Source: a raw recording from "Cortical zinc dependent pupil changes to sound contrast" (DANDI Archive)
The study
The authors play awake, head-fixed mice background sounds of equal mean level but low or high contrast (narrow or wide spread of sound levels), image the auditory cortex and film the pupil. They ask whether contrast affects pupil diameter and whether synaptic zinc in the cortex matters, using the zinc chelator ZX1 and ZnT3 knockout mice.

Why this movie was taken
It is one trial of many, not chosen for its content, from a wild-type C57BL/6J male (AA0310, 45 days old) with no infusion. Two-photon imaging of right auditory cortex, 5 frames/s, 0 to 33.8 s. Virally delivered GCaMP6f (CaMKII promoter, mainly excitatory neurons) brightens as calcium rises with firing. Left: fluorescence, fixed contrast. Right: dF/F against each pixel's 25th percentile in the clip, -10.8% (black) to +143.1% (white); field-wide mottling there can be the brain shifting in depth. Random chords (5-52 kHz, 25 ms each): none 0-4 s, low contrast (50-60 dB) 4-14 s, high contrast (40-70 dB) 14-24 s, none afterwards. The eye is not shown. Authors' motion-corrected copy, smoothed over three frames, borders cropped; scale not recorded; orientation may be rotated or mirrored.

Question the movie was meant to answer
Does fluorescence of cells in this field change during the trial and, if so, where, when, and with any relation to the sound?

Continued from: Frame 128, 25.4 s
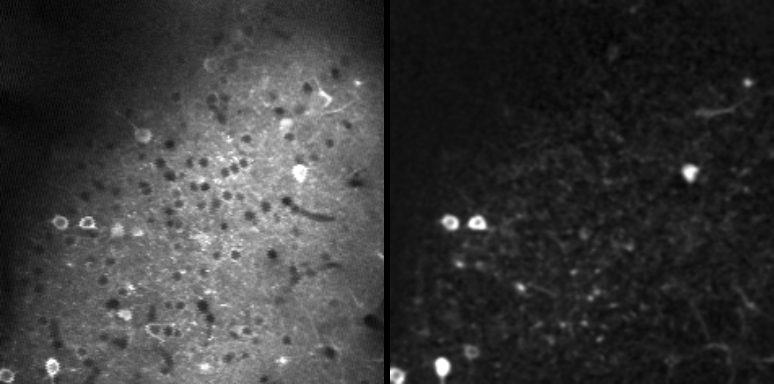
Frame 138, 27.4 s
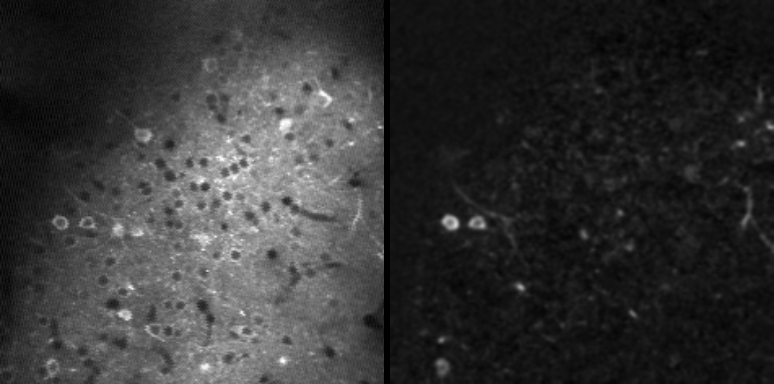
Most of the active neurons probably stop or slow their firing two to three seconds into silence, one after another. The edge cell goes first, halved by 26.0 s and near baseline by 26.8 s, with the third corner ring fading over the same second. The corner neuron between them declines steadily from about 25.4 s and is a faint ring by 27.4 s. The triangular cell dims from 25.8 to 26.6 s, recovers to a clear second peak near 27.2 s, as a fresh burst would produce, and falls again by 27.4 s, while its dim-edge neighbour stays strongly raised. So close a pair losing calcium so unequally suggests separate firing histories, and the staggered declines argue against one shared shut-off.

The bright-side soma holds until 26.0 s and then falls most of the way by 26.6 s, a smooth decay with about the time course of GCaMP6f, so its firing probably stopped. Fine processes become visible in its place as the tissue returns toward its earlier depth, which may add a little.

Meanwhile a long forked process, probably a dendrite, returns beside the triangular cell and weakens by 27.4 s, and another neurite strengthens near the bright-side margin. No sound change explains these events.

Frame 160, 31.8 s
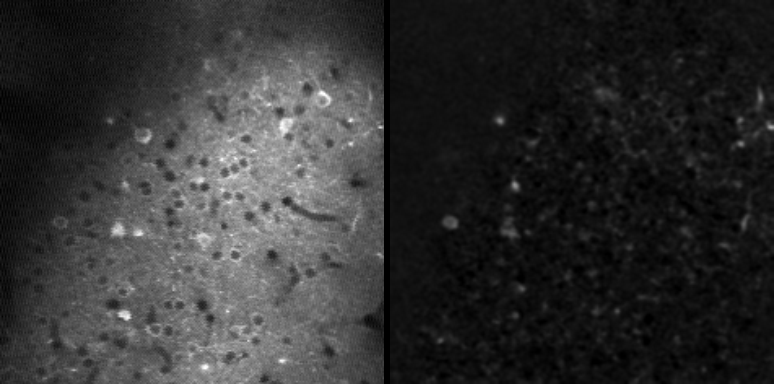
The longest-active neuron in this field drops to a low level about seven seconds into silence. The dim-edge neuron stays raised through 31.0 s, with a dip near 30 s and a recovery, then falls clearly by 31.8 s to a faint cell. Its outline survives and the plane is steady, so slower firing and calcium clearance explain this better than loss of focus. Its activity spanned late high contrast and several seconds of silence, so it follows neither sound state.

The triangular cell next to it is nearly gone by 28.2 s, and the middle corner cell fades away by 30.4 s, probably because both stop firing. The third corner ring, one of the cells that fired at sound offset, lights again at 30.4 s, peaks near 30.8 s and is lost by 31.4 s, so it fires a brief burst in silence with no sound change near it.

A bright spot near the thin process of a dim-side soma appears by 28.8 s, peaks near 30.0 s and again near 31.4 s, and is dimming by 31.8 s, as repeated local calcium entry would do. The forked process fades by 30.4 s.

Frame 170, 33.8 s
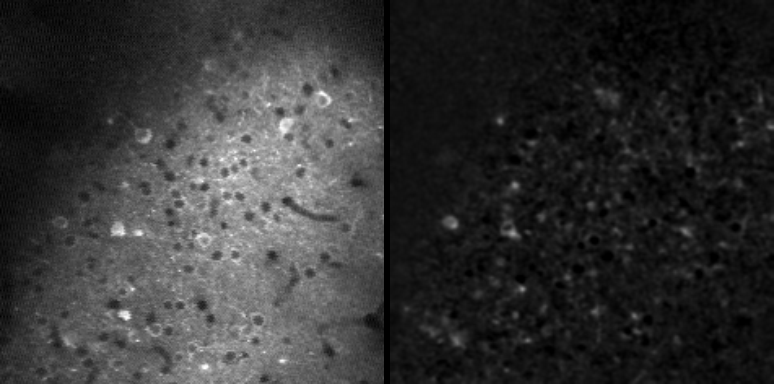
The cortex ends the trial quiet, about ten seconds into silence, with no strong new firing. The dim-edge neuron does not decline to its resting level: its soma rises and falls twice on a low plateau and is slightly brighter at 33.8 s, so occasional spikes may still be keeping its calcium above baseline.

In the lower corner a small spot flares at 32.2 to 32.4 s and gives way to a diffuse patch at 32.8 s, which fades and returns at 33.8 s. Both times, nuclei darken against a patchy neuropil. At 33.8 s the neurites at the bright-side margin also weaken in the raw fluorescence and a mid-field soma becomes a clear ring, so this last change may be another small depth shift.

Across the trial, many neurons fired on their own schedules, in silence and in high contrast. Shared bouts lay on top of this: three arose before the chords, the third running into sound onset, and others came at the contrast step and at sound offset. The cells that fired together at offset included several already active in the first silence. The timing of the later bouts suggests a link to sound or arousal, but one trial cannot establish a response.

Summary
Excitatory neurons in auditory cortex take in calcium when they fire, so GCaMP6f reports bursts as brightening that outlasts the spikes. In silence (0-4 s), single somata brightened in turn and three shared bouts lifted the neuropil, the mesh of dendrites and axons, near 1.2, 2.8 and 4 s. The third began about half a second before the chords, ran into their onset and then declined over three seconds of low contrast, which brought no sustained build-up. At the step to high contrast the neuropil rose about 7% and fell back within two seconds. A lower-field soma lit at 15.0 s and a corner soma climbed from about 15.6 s. From 16.8 to 21.4 s the brain was displaced in depth while the pupil widened steeply. A dim-edge neuron rose strongly from 21.8 s. At sound offset the neuropil reached its highest level (24.2 s). Three corner neurons, the marginal neuron and a small soma beside the dim-edge cell brightened with it, and two more cells were bright by 24.8 s. Most faded in sequence by about 28 s. The dim-edge neuron dropped at 31.8 s and kept a low signal to 33.8 s.

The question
Partly. Fluorescence of individual cells does change: the lower-edge soma (0.0 s), the marginal soma (0.8-4 s and again at 24.4 s), the corner soma (16-21 s and 25 s), the dim-edge neuron and corner group (24.2 s) and the triangular cell (24.8 s) are the clearest. These changes probably reflect firing. The neuropil rises near 4, 14 and 24 s are probably calcium too, because vessels and nuclei held their form at 4 and 14 s and drifted only modestly at 24 s, whereas the large displacement at 17-21 s barely changed mean brightness. Shifting the three sound times around the trial matched this alignment in only about 1% of cases, but the first rise began before the sound and a similar bout arose in silence. Single trials from two other mice with the same low-to-high step also brightened at it, by about 3 and 6%. Of three with the reverse step, two did not and one rose later. A link to sound or to sound-triggered arousal is therefore plausible, not shown, and the contrasts cannot be compared from one trial.

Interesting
1. The dim-edge neuron stayed raised for roughly ten seconds while its neighbours came and went. It climbed as the pupil widened, yet fell while the pupil was still widening, so arousal alone does not explain it. It could be firing persistently, or clearing calcium slowly because of an unusual physiological state. I am fairly sure of the signal, unsure of the cause. Cell-attached recording during imaging, and its behaviour across trials, would tell.

2. Cells that fired together at sound offset had fired before in silence: the marginal neuron, the edge cell, the third corner ring and the small soma beside the dim-edge neuron. The same ensemble may be reused by spontaneous and sound-linked bouts, then shut off cell by cell. Confidence is moderate for the repeats, low for an ensemble. Pairwise correlations over many trials, including silent ones, and targeted single-cell stimulation would test this.

3. The one large depth shift (16.8-21.4 s) came well after the contrast step, as pupil radius rose from 174% (14-16 s) to 312% (20-22 s) of its pre-sound mean. The animal probably moved or became aroused. In other mice, whisking with small body twitches can be triggered by sound and is followed by pupil dilation (PMC13326863). The pupil kept widening in the final silence, to 401%, so it does not simply follow the sound. Confidence is moderate. Body video and a calcium-independent structural marker, over many trials, would test it.

